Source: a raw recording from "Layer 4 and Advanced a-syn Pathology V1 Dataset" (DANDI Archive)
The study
Alpha-synuclein preformed fibrils, which seed Lewy-like aggregates, were injected into mouse primary visual cortex (V1), and neuronal calcium was imaged there in vivo: in layer 4 at 3-6 months, and in a different mouse line at an advanced stage.

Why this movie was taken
It is one of many recordings collected to follow V1 activity after injection, and was not chosen for what it shows. It is a spontaneous run in a live Scnn1a-Cre:GCaMP8s mouse, 6 months after injection; the file does not say whether fibrils or control. Two-photon GCaMP8s, mainly in layer 4 excitatory neurons, brightens when they fire and does not label aggregates. Left: fluorescence, fixed contrast. Right: same field, dF/F above each pixel's 30th percentile in this clip, 0% (black) to +52% (white); fine speckle is noise, embossed edges are tissue motion. The 150 frames cover 0-59.6 s, 0.4 s apart, each averaging 4 raw frames (10 Hz), so faster events are blurred. Frames were rigidly aligned (shifts up to 2 px), resized and smoothed; bleaching is uncorrected. Scale not recorded; view may be rotated or mirrored. No stimulus is listed.

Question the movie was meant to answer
Which cells or areas, if any, change in calcium signal during this spontaneous run, when, and are any changes isolated or shared?

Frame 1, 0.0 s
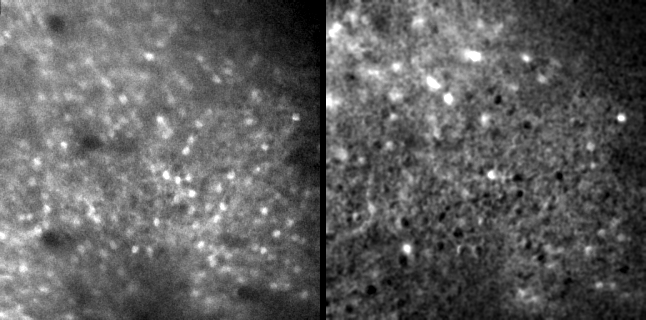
Layer 4 of the visual cortex is filmed here with its excitatory neurons carrying GCaMP8s. These cells normally receive thalamic input and excite one another and the layers above, under the control of local inhibitory neurons that should be largely unlabelled. When a cell spikes, calcium enters through voltage-gated channels, GCaMP8s brightens, and the signal fades as calcium is pumped out. With no stimulus listed, the run probes ongoing activity, driven by recurrent and thalamic input and by the animal's behavioural state. Fibril-seeded synuclein could alter that activity, but the treatment here is unknown and aggregates are invisible.

The network is sparsely active at the start. Roughly ten compact, soma-sized spots stand well above their own baselines, most of them in one half of the field (the near half), with two close neighbours active together and a few isolated cells elsewhere. Most neurons in the bright central cluster are not raised, so their resting brightness probably reflects indicator level or depth rather than firing. Many of them appear as dark spots, which suggests that the tissue sits slightly off its usual position or focus, so some of the apparent soma signal may be displacement. Around the main active group the neuropil is about 25% above baseline, against about 13% elsewhere, perhaps from shared dendritic and axonal activity, though out-of-focus light, the displacement or early bleaching could contribute. The dark ovals are probably blood vessels. One frame cannot tell whether these cells started firing together.

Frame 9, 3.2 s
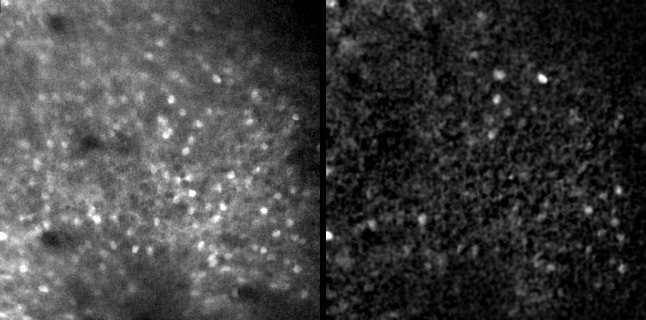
The network turns over its active cells rather than holding one group on. The neurons that led at the start, including the neighbouring pair, dim sharply within 0.4 s, as expected if brief bursts ended and calcium was cleared. The pair has almost merged with its surroundings by 1.2-1.6 s, while the leader above it stays raised to about 2.8 s. The tissue is still settling towards its usual position over the first second, so the earliest drop may be partly displacement. The surrounding neuropil does not fade away with the leaders: it falls from about 25% to 17% above baseline in the first 0.4 s, then holds near 15% until 2.8 s. That plateau suggests sustained shared activity, though early bleaching or a focus shift could add to it.

Other neurons take over at different times. One upper cell, already raised at 0.4 s, stays bright through 3.2 s, probably through repeated spiking. A neighbour joins by 1.2 s, and a third brightens between 2.0 and 2.8 s. Scattered cells on the far side peak around 0.8-2.0 s, then weaken, and a cell at the near edge comes on by 2.4 s. This staggering suggests largely separate recruitment, without a visible travelling wave.

By 3.2 s the diffuse signal has halved across the field while a few somata stay active, perhaps because shared synaptic drive fell, although tissue movement could contribute.

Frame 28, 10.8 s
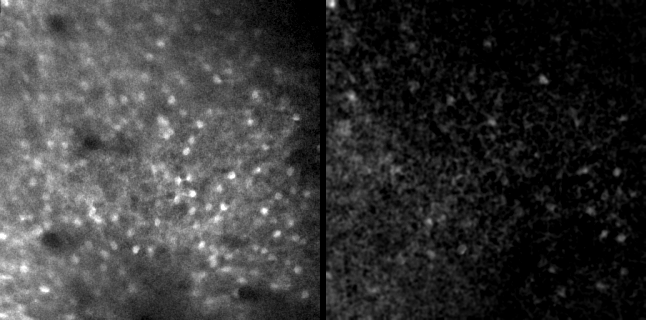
Layer 4 now produces a shared event that starts locally and spreads. The neuropil falls almost to baseline by 3.6-4.0 s, then rises first in the lower part of the far half, strongest near a dark vessel-like oval. At 4.4 s it is about 12% up there, with roughly ten somata raised within it, while the upper near part is silent. By 4.8 s the other far and near parts have joined, and by 5.2 s the upper near part rises last as the origin weakens. The front crosses the field in roughly half a second, and the fine structure of the tissue stays in register, so a tilt in focus is an unlikely cause. A volley of thalamic or recurrent excitation probably began locally and passed to neighbouring dendrites and axons. Spontaneous propagating waves are known from rat visual cortex under anaesthesia (PMC3733618); here one event is too little to establish the mechanism.

Briefer, nearly simultaneous broad rises follow at 6.0, 8.0 and 10.4 s, the first with some tissue displacement, separated by quiet at 7.2 and 9.2 s. Single neurons keep their own timing. The upper cell is almost dark at 4.0-4.4 s, fires again from 4.8 to 6.8 s, then fades. A far-edge neuron is active from 4.8 to 8.0 s. A near-half neuron builds from 7.6 s to a peak near 10.0 s, and one near the centre flares at 8.8 s and again at 9.6 s. By 10.8 s weak diffuse signal remains mainly in the near half.

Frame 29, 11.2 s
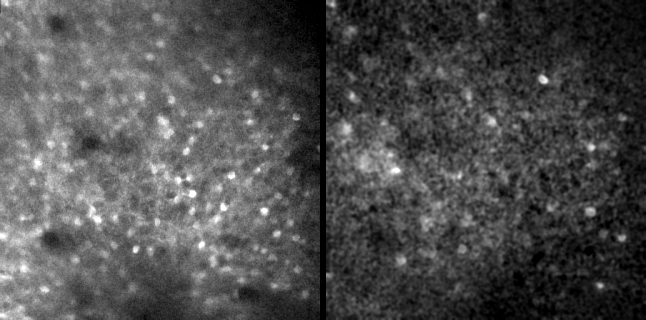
Layer 4 rises again within 0.4 s after a brief dip, as the second pulse of shared activity: the neuropil had already lifted by about 13% at 10.4 s and fell at 10.8 s, when what remained lay mainly in the near half. Now it lifts across most of the field. It is strongest in the near half, around a cell to one side of centre that brightens sharply from near baseline, and weakest toward the lower far corner. Widespread thalamic or recurrent input, perhaps with a change in arousal, could depolarise many dendrites and axons together. No behavioural measure is shown to test this.

The somata do not respond uniformly. An upper cell that was weakly raised becomes one of the brightest, its ring shape fitting indicator in cytoplasm around a darker nucleus, and several cells on the far side also rise. Others that were raised at 10.8 s fade. This could reflect selective spiking on top of common drive. The tissue shows no sign of displacement at this moment, so a depth shift is an unlikely explanation, although some of the diffuse light may come from neuropil above or below the focal plane.

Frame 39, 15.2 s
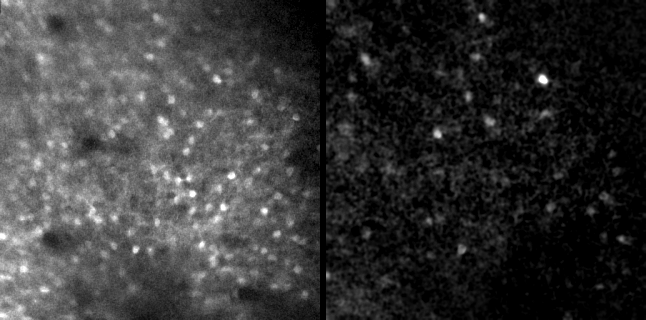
Layer 4's shared drive moves and pulses before the network quiets. At 11.6 s the neuropil signal is strongest in the far half, having led in the near half 0.4 s earlier. It drops by 12.0 s, returns at 12.4 s, peaks near 12.8 s at about 17% above baseline and favours the near half, then wanes, lasting longest there. A shorter broad rise at 14.8 s comes with slight tissue movement, and by 15.2 s little remains. Fluctuating thalamic or recurrent input would fit. The shift of the leading half suggests that neighbouring territories are driven at slightly different times, although 0.4 s steps cannot show whether activity spread from one to the other.

Individual neurons keep their own timing. The cell that flared beside the neuropil patch has faded by 12.0 s, suggesting a short burst. The upper cell stays bright for the full 4 s and strengthens as the neuropil falls; GCaMP8s normally decays within about a second, so it is probably spiking repeatedly. A more central cell is strong from 12.4 to 14.8 s, a lower cell peaks near 13.2 s, and a cell at the top edge peaks near 14.0-14.4 s. Another near the centre stands out only at 15.2 s, after the shared signal has faded, so somatic firing does not simply track the common drive.

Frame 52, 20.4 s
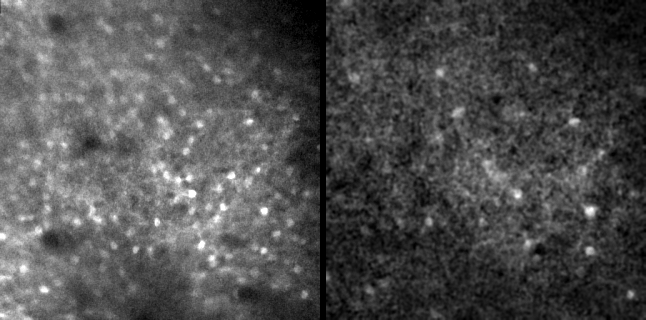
Layer 4 passes through a few seconds of sparse firing, a rise confined to one half, and then another broad shared rise. By 16.0 s the neuropil is almost silent and the central cell from 15.2 s is already back near baseline, as after a short burst. Single neurons flicker on at 15.6 and 16.8 s, the second within a brief weak lift of the whole field. From 17.6 to 18.8 s the near half stays raised by about 5-10% while the far half is almost dark. The tissue holds its register, so this is probably local synaptic drive rather than a tilt in focus, and it outlasts most of the broad pulses. The persistent upper cell fires through the lull and this regional rise, fades by 18.8 s and is near baseline by 19.6 s, so its probable repeated spiking ended without any visible shared event to stop it.

Between 19.6 and 20.4 s the neuropil lifts across the field in steps, strongest around the central cluster, and several mostly new somata brighten within it. One upper cell was already raised at 18.8 s. Returning thalamic or recurrent drive could explain this, and the tissue shows no clear displacement that would turn the recruitment into an artefact.

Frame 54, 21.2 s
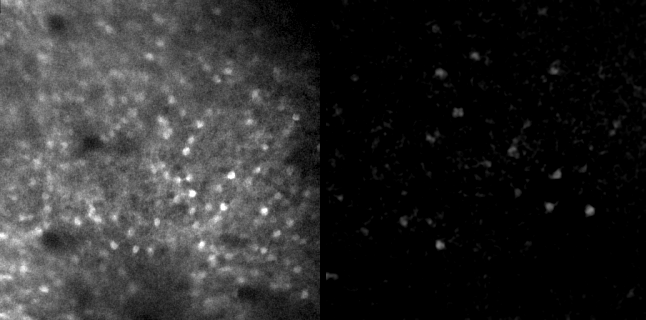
Layer 4's second broad event collapses within about 0.8 s, leaving a handful of active neurons. The neuropil signal is already weaker at 20.8 s and at or below baseline almost everywhere by 21.2 s, including around the central cluster where it was strongest. The shared drive probably ended, perhaps aided by local inhibition, and calcium was cleared from dendrites and axons. The tissue stays in register through the fall, so a depth shift is unlikely, though a small change in overall brightness cannot be excluded.

The neurons do not switch off together. A central-cluster cell and one above it fade by 20.8 s, as after brief bursts, whereas a cell toward the far side stays raised throughout, though weakening. Its neighbour flares at 20.8 s, while the neuropil is falling, and remains raised at 21.2 s. Another nearby cell and a lower one stand out only at 21.2 s. This late firing again suggests individual timing beyond the shared drive.

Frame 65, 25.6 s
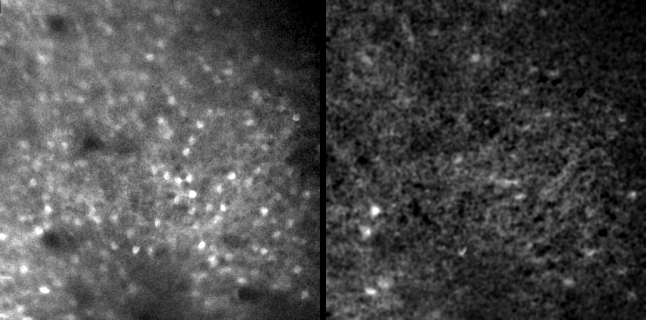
Layer 4 passes through a broad rise, a lull, and then a series of shared rises in different parts of the field. By 22.0 s the neuropil has lifted again, less than a second after the last collapse, with three widely separated somata flaring: an upper cell, one at the far edge and one below it. The neuropil falls sharply by 22.8 s and the edge cell weakens and soon vanishes, as after a brief burst. The upper cell, already faintly raised at 21.2 s, stays strong at 22.8 s, then weakens but remains above baseline to 25.6 s, probably through slowing but repeated spiking.

After near-silence at 23.2 s, faint neuropil signal returns in the far half and at 24.4 s rises in the lower far part to about 12%, the same territory where the event at 4.4 s began. It falls by 24.8 s, reappears around the lower near corner at 25.2 s, and is broad at 25.6 s. This order could reflect activity passing across the field, but the gap at 24.8 s makes separate local drives equally possible. Two cells beside the lower vessel-like oval flare at 25.6 s, and a pair near the bottom, already raised at 24.8-25.2 s, strengthens. Streaked texture at 25.6 s shows slight tissue movement, so the soma outlines there are less reliable, although small sideways movement alone would not lift a whole field.

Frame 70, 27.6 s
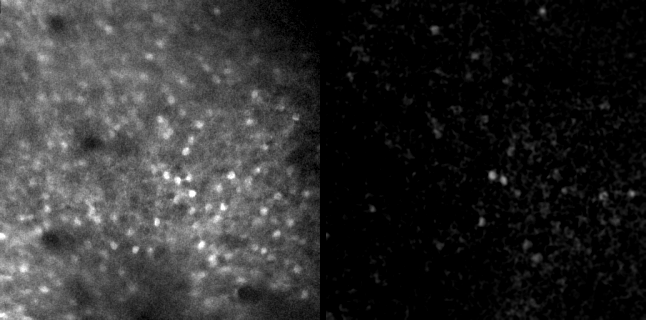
Layer 4's latest broad rise ends within 0.4 s, but some local firing outlasts it. The neuropil drops sharply by 26.0 s, when the streaked texture also clears, so tissue movement probably inflated that rise. The two cells beside the lower vessel-like oval remain visible, which supports real activity there. The upper one is still strong at 26.0 s, then dims to a faint trace by 27.2 s, as if a brief burst ended and calcium was cleared. Its neighbour stays weakly raised to 26.8 s, while the bottom pair fades sooner.

A neighbouring pair in the central cluster stands out by 26.0 s, weakens through 26.8 s, then brightens again at 27.2 s, led by one member. This suggests renewed spiking, perhaps from shared input or mutual excitation. A weaker diffuse rise at 26.8-27.2 s accompanies this second brightening, but the pair remains raised at 27.6 s after the neuropil has largely fallen, leaving only faint signal toward the lower far side. Two isolated upper cells also persist weakly.

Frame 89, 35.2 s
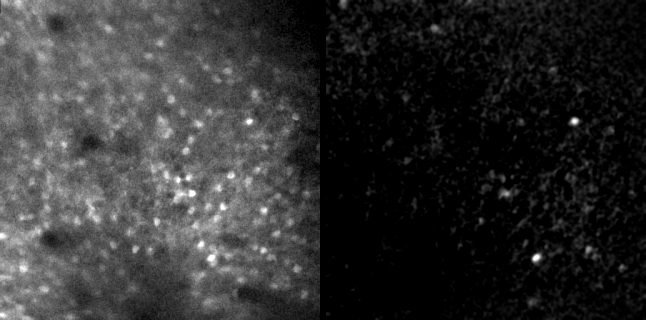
Layer 4 passes through several weak diffuse rises while active somata keep changing. The neuropil lifts at 28.4-28.8 s and 30.0-30.8 s, has mostly faded by 31.2 s, and rises more strongly at 32.4-32.8 s in the upper near half. It falls at 33.2 s, when the tissue is briefly displaced, returns for a moment at 33.6 s, and lifts again across the field at 34.4-34.8 s before fading by 35.2 s. Regional synaptic drive could explain the near-half bias at 32.4-32.8 s, when the tissue was in register.

Three upper far-side cells are recruited in turn: the uppermost from 29.2 s, one of two neighbours below it from 30.0 s and the other from 30.8 s. The neighbours peak at 31.6-32.0 s, as the diffuse signal is low, and remain visible at 32.8 s. The earlier central pair is weakly raised together at 30.0 s, one member alone brightens at 32.4-32.8 s, and both rise at 34.8 s with the field. A third neighbour is active from 33.6 s. Such mixed timing gives little support to mutual excitation. A far-side cell and a lower cell, weakly raised at 33.6-34.0 s, flare together at 34.4-34.8 s within the shared rise and stay bright at 35.2 s in an otherwise quiet network, so shared drive may have started these bursts. One isolated upper cell stays weakly raised throughout, perhaps from low-rate spiking.

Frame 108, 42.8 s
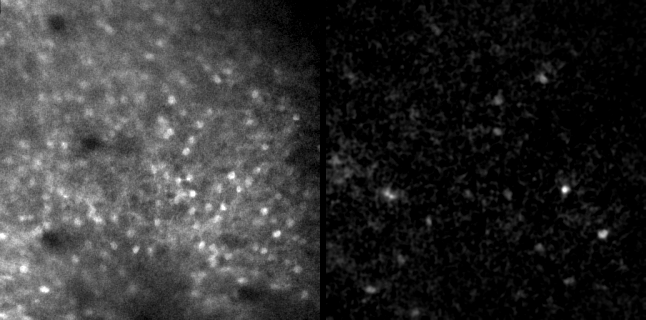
Layer 4 repeats a regional event, then activates the opposite half, while one neuron fires on its own schedule. From 35.6 to 36.4 s the neuropil builds in the lower far half, with a row of somata raised near the lower vessel-like oval, in the territory that rose at 4.4 and 24.4 s. Weaker diffuse signal covers the rest of the field at 36.4 s. The lower cell that flared at 34.4-35.2 s is still raised among them, while its far-side counterpart has nearly faded. The patch is gone by 36.8 s. Its return suggests a local group sharing synaptic input, but tissue in this part is slightly displaced for several seconds around the event, so on its own it is moderate evidence. From 38.0 to 38.8 s the near half rises instead, with a few somata in its lower part, while the lower far part stays dark.

A far-side neuron just above the first patch begins to rise at 35.6 s, is bright from 36.4 s and stays so to 39.6 s, outlasting the event, probably through repeated spiking. A broad rise at 39.2 s carries movement artefact, so its soma pattern is weak evidence of recruitment. By 40.4 s that neuron has almost faded and the field is nearly silent. It is strong again at 41.6 s, suggesting renewed firing, then weakens a little as a lower far-side cell strengthens and a near-half cell flares by 42.8 s.

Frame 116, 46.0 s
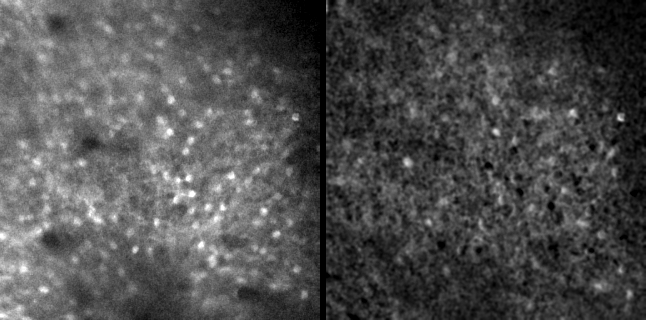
Layer 4 shows a brief shared rise at 43.2 s, then quiets while a few neurons fire in separate bouts. As the neuropil lifts, a lower near-half neuron flares while the near-half cell from 42.8 s fades. The far half falls first, and by 44.0 s diffuse signal survives only in the near half; it is nearly gone by 44.8 s. Regional drive ending at different times explains this best, because the tissue there is close to its usual register. At 45.2 s a weak rise appears in the lower far part, where regional activity has returned several times.

The repeatedly active far-side neuron is strong at 43.2 s, faint at 44.0-44.4 s and bright again at 44.8 s, probably a new burst since its surroundings stay dark. Of two upper central cells, the upper leads at 44.8 s and the lower is stronger at 45.2-45.6 s, arguing for independent spiking.

The broad rise at 46.0 s, about 13% in every part of the field, is hard to interpret: many somata turn into dark spots and others change in sharpness, so the tissue has moved a little, perhaps because the animal did. Slight sideways movement would not raise the average signal, but a depth change could. The lower central cell remains raised through it.

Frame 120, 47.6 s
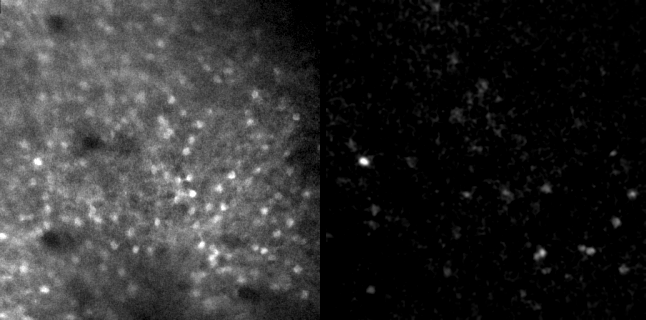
Layer 4 combines one sustained neuron with a late local recruitment inside a brief shared rise. As the suspect broad rise recedes at 46.4 s, a near-half neuron jumps from near baseline and stays among the brightest through 47.6 s. Its soma also brightens in the fluorescence while its surroundings dim, so it is probably spiking repeatedly. An upper cell flares with it but weakens by 46.8 s and is nearly gone by 47.2 s, as after a short burst, and a far-edge cell peaks at 46.8 s and has faded by 47.6 s.

The lower far half then recruits several somata: two groups emerge at 46.8 s, during clear tissue movement, and by 47.2 s, with the movement over, cells above and beside them join. The neuropil lifts across the field at 47.2 s, most in the upper near part, with a second focus around these somata. Similar somatic recruitment there at 4.4 and 36.4 s suggests recurring shared input.

By 47.6 s neuropil signal vanishes almost everywhere while these somata remain, dimmer. Ending drive and calcium clearance fit. The tissue is in register, so a depth shift is unlikely, although a small brightness change cannot be excluded.

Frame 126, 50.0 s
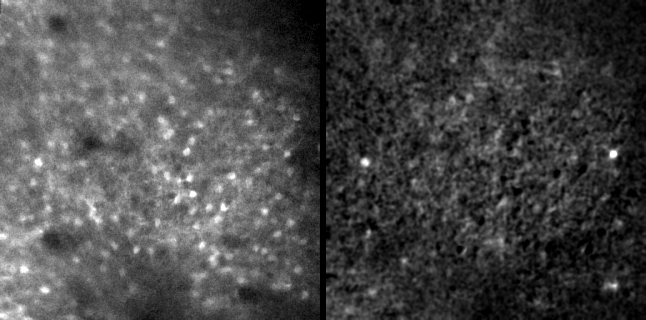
Layer 4 is mostly quiet here, with two widely separated neurons sustaining activity while the lower far half shows another weak regional rise. The near-half neuron that flared at 46.4 s stays bright to 50.0 s, far longer than one GCaMP8s transient should last, so it is probably still spiking repeatedly. The far-edge neuron that had fallen silent by 47.6-48.0 s fires again from 48.4 s and strengthens in steps to 50.0 s, when its soma also stands out in the fluorescence. This second bout suggests accumulating calcium from continued or faster firing.

Neuropil in the lower far corner rises at 48.4-48.8 s and fades by 49.6 s, after the somata recruited there had already dimmed. The tissue is in register and the same territory has risen repeatedly, so a tilt in focus is unlikely; the signal could reflect subthreshold or incoming axonal activity.

The abrupt field-wide rise at 50.0 s is weak evidence of shared drive: dark soma-sized spots and embossed texture show that the tissue moved.

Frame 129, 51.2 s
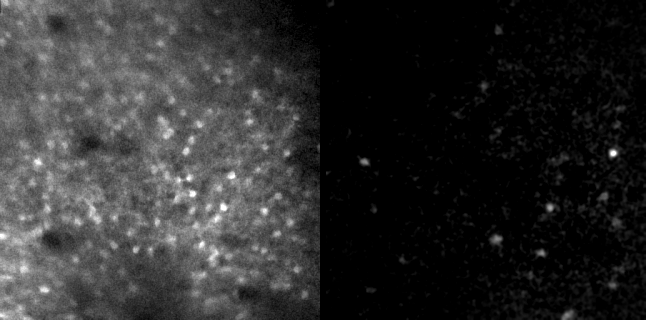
Layer 4 leaves the broad rise with a short burst of local recruitment, then falls almost silent. The rise persists at 50.4 s with fewer dark soma-shaped spots and a diffuse lift in the upper centre, so some real shared drive probably accompanied the movement seen at 50.0 s. The signal then drops sharply by 50.8 s and is nearly gone from the near half by 51.2 s, with faint traces left on the far side. Drive ending and calcium clearance fit, though so even a loss may include a depth or brightness shift.

The neurons again follow their own timing. A lower central cell flares at 50.4 s and a neighbour toward the far side peaks at 50.8 s. Both dim by 51.2 s, as after brief bursts, while a third cell nearby strengthens slightly. The near-half neuron finally weakens after about 4 s, probably as its repeated spiking slows. The far-side neuron stays strong throughout despite the dark surroundings, so it is probably still spiking.

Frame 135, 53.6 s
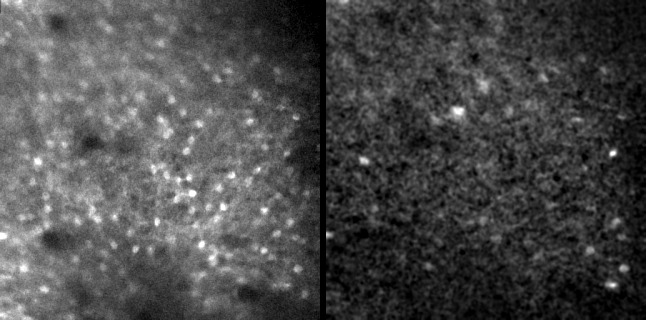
Layer 4 moves from brief scattered firing into another broad rise, this time building over about 0.8 s. At 51.6 s a lower near-half neuron flares above several weakly raised neighbours; it is still raised at 52.0 s and has faded by 52.4 s. Embossed texture at 52.0 s makes other apparent recruitment there unreliable. An upper central cell stands out at 52.4 s, and both it and the weak diffuse signal are nearly gone by 52.8 s, as after a short burst.

The neuropil then lifts at 53.2 s, first in the far half, with several far-edge somata raised, and by 53.6 s is strongest in the upper near half. There one neuron jumps from near baseline to among the brightest, consistent with spiking on top of shared thalamic or recurrent drive. The tissue is in register, so a depth shift probably adds little. The near-half neuron that had weakened brightens again, suggesting renewed firing, while a few lower far-corner cells become active. The far-side neuron stays raised throughout, fluctuating in strength, so it probably keeps spiking independently of the shared signal.

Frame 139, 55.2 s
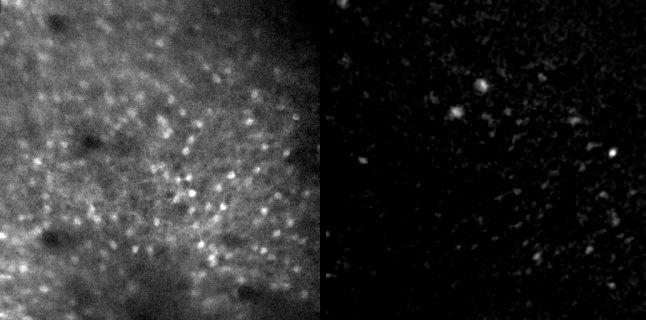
Layer 4's broad rise breaks up over about 1.6 s while a pair of upper neurons keeps firing. The neuropil weakens by 54.0 s, and by 54.4 s what remains favours the far half, so shared drive probably ended later there. By 55.2 s it is nearly gone everywhere. Calcium clearance fits the earlier decline, but the abrupt final drop may include a depth or brightness shift.

The upper neuron that jumped at 53.6 s dims at 54.0 s, then strengthens through 54.8 s, suggesting a second bout of spikes. Its neighbour, only weakly raised at first, climbs as the surrounding neuropil falls and matches it by 54.8 s. Both outlast the diffuse signal, so they are probably spiking repeatedly, perhaps with some shared input, though their onsets differ. The near-half neuron fades steadily, as if its renewed firing were slowing, while the far-side neuron stays bright. In the lower far half, the corner cells fade and another cell flares briefly at 54.8 s.

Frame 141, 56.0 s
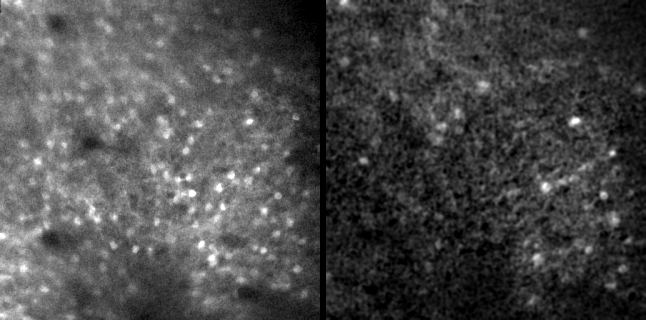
Layer 4 enters another shared rise as the leading neurons change again. Weak neuropil signal returns by 55.6 s and is broader by 56.0 s, favouring the upper and far parts while the lower near half stays darker. Renewed regional drive could explain this, though a depth or brightness shift may contribute, as it may have to the preceding near-silence.

The upper pair dims through the rise, the lower member more, as if their bouts were ending and calcium was clearing; two small spots beside it brighten weakly. A lower far-side cell appears first, at 55.6 s. Two other far-side neurons then flare within 0.4 s and brighten in the fluorescence too, supporting real spiking.

From one, a beaded line of raised signal runs toward the persistent far-side neuron, itself now weaker. This may be an in-plane dendrite carrying calcium from spikes or synaptic input, but aligned neuropil or movement could mimic it, and it does not show a connection.

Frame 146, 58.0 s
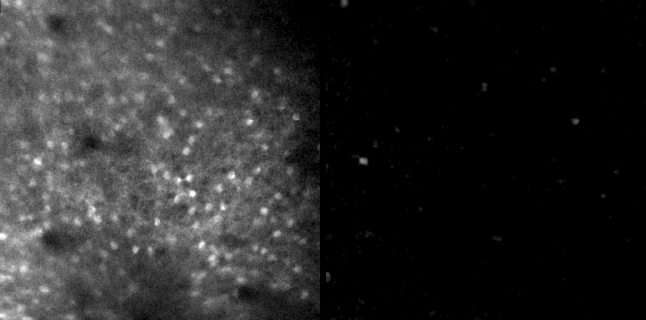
Layer 4's shared rise peaks and fades as firing passes to other cells. The neuropil is broadest at 56.4 s, drops by 56.8 s, and partly recovers at 57.2 s, suggesting weakening, fluctuating drive. By 58.0 s it is almost absent everywhere. So abrupt and uniform a loss, with dimmer fluorescence across the field, may include a change in brightness; the tissue stays in register, so a depth shift is less likely.

A near-half neuron, probably the one that faded before 55.2 s, strengthens from 56.4 s and remains brightest at 58.0 s, suggesting renewed repeated spiking. One far-side neuron that flared at 56.0 s dims by 56.8 s but stays faintly visible; the other is gone by 56.4 s. The persistent far-side neuron fades by 57.2 s, ending a roughly 8 s bout. A lower central cell builds to a brief peak at 57.6 s.

The beaded line vanishes by 56.4 s, but one spot along it reappears independently, so it may have included a separate cell, weakening the dendrite interpretation.

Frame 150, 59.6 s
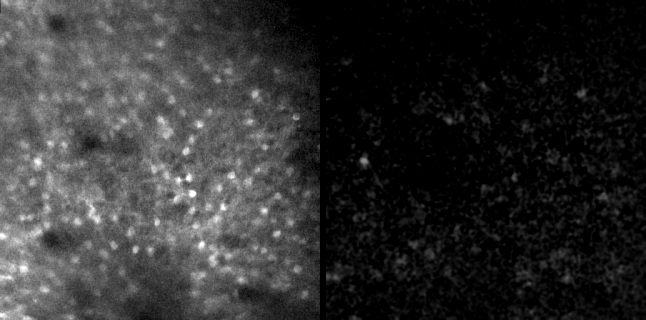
Layer 4 ends the run with weak, fluctuating shared signal and two neurons that keep firing on their own schedules. The neuropil lifts by 58.4 s across the middle and lower field, with a few somata raised within it. It turns patchy by 58.8 s, nearly vanishes at 59.2 s and returns faintly at 59.6 s, favouring the lower field. Fluctuating synaptic drive is possible, but this fast, low-amplitude flicker could equally reflect small depth or brightness shifts.

The near-half neuron stays raised throughout, though weaker by 59.2 s, so its bout of probable repeated spiking has lasted over 3 s. A far-side cell, faint at 58.0 s, remains visible even in the 59.2 s lull, supporting its own firing. Another far-side neuron has faded by 58.4 s, and one above it emerges at 58.8 s, also brightening in the fluorescence.

Across the run, isolated bursts, sustained bouts and regional or broad rises all occur, but without the treatment or a control none can be attributed to synuclein pathology.

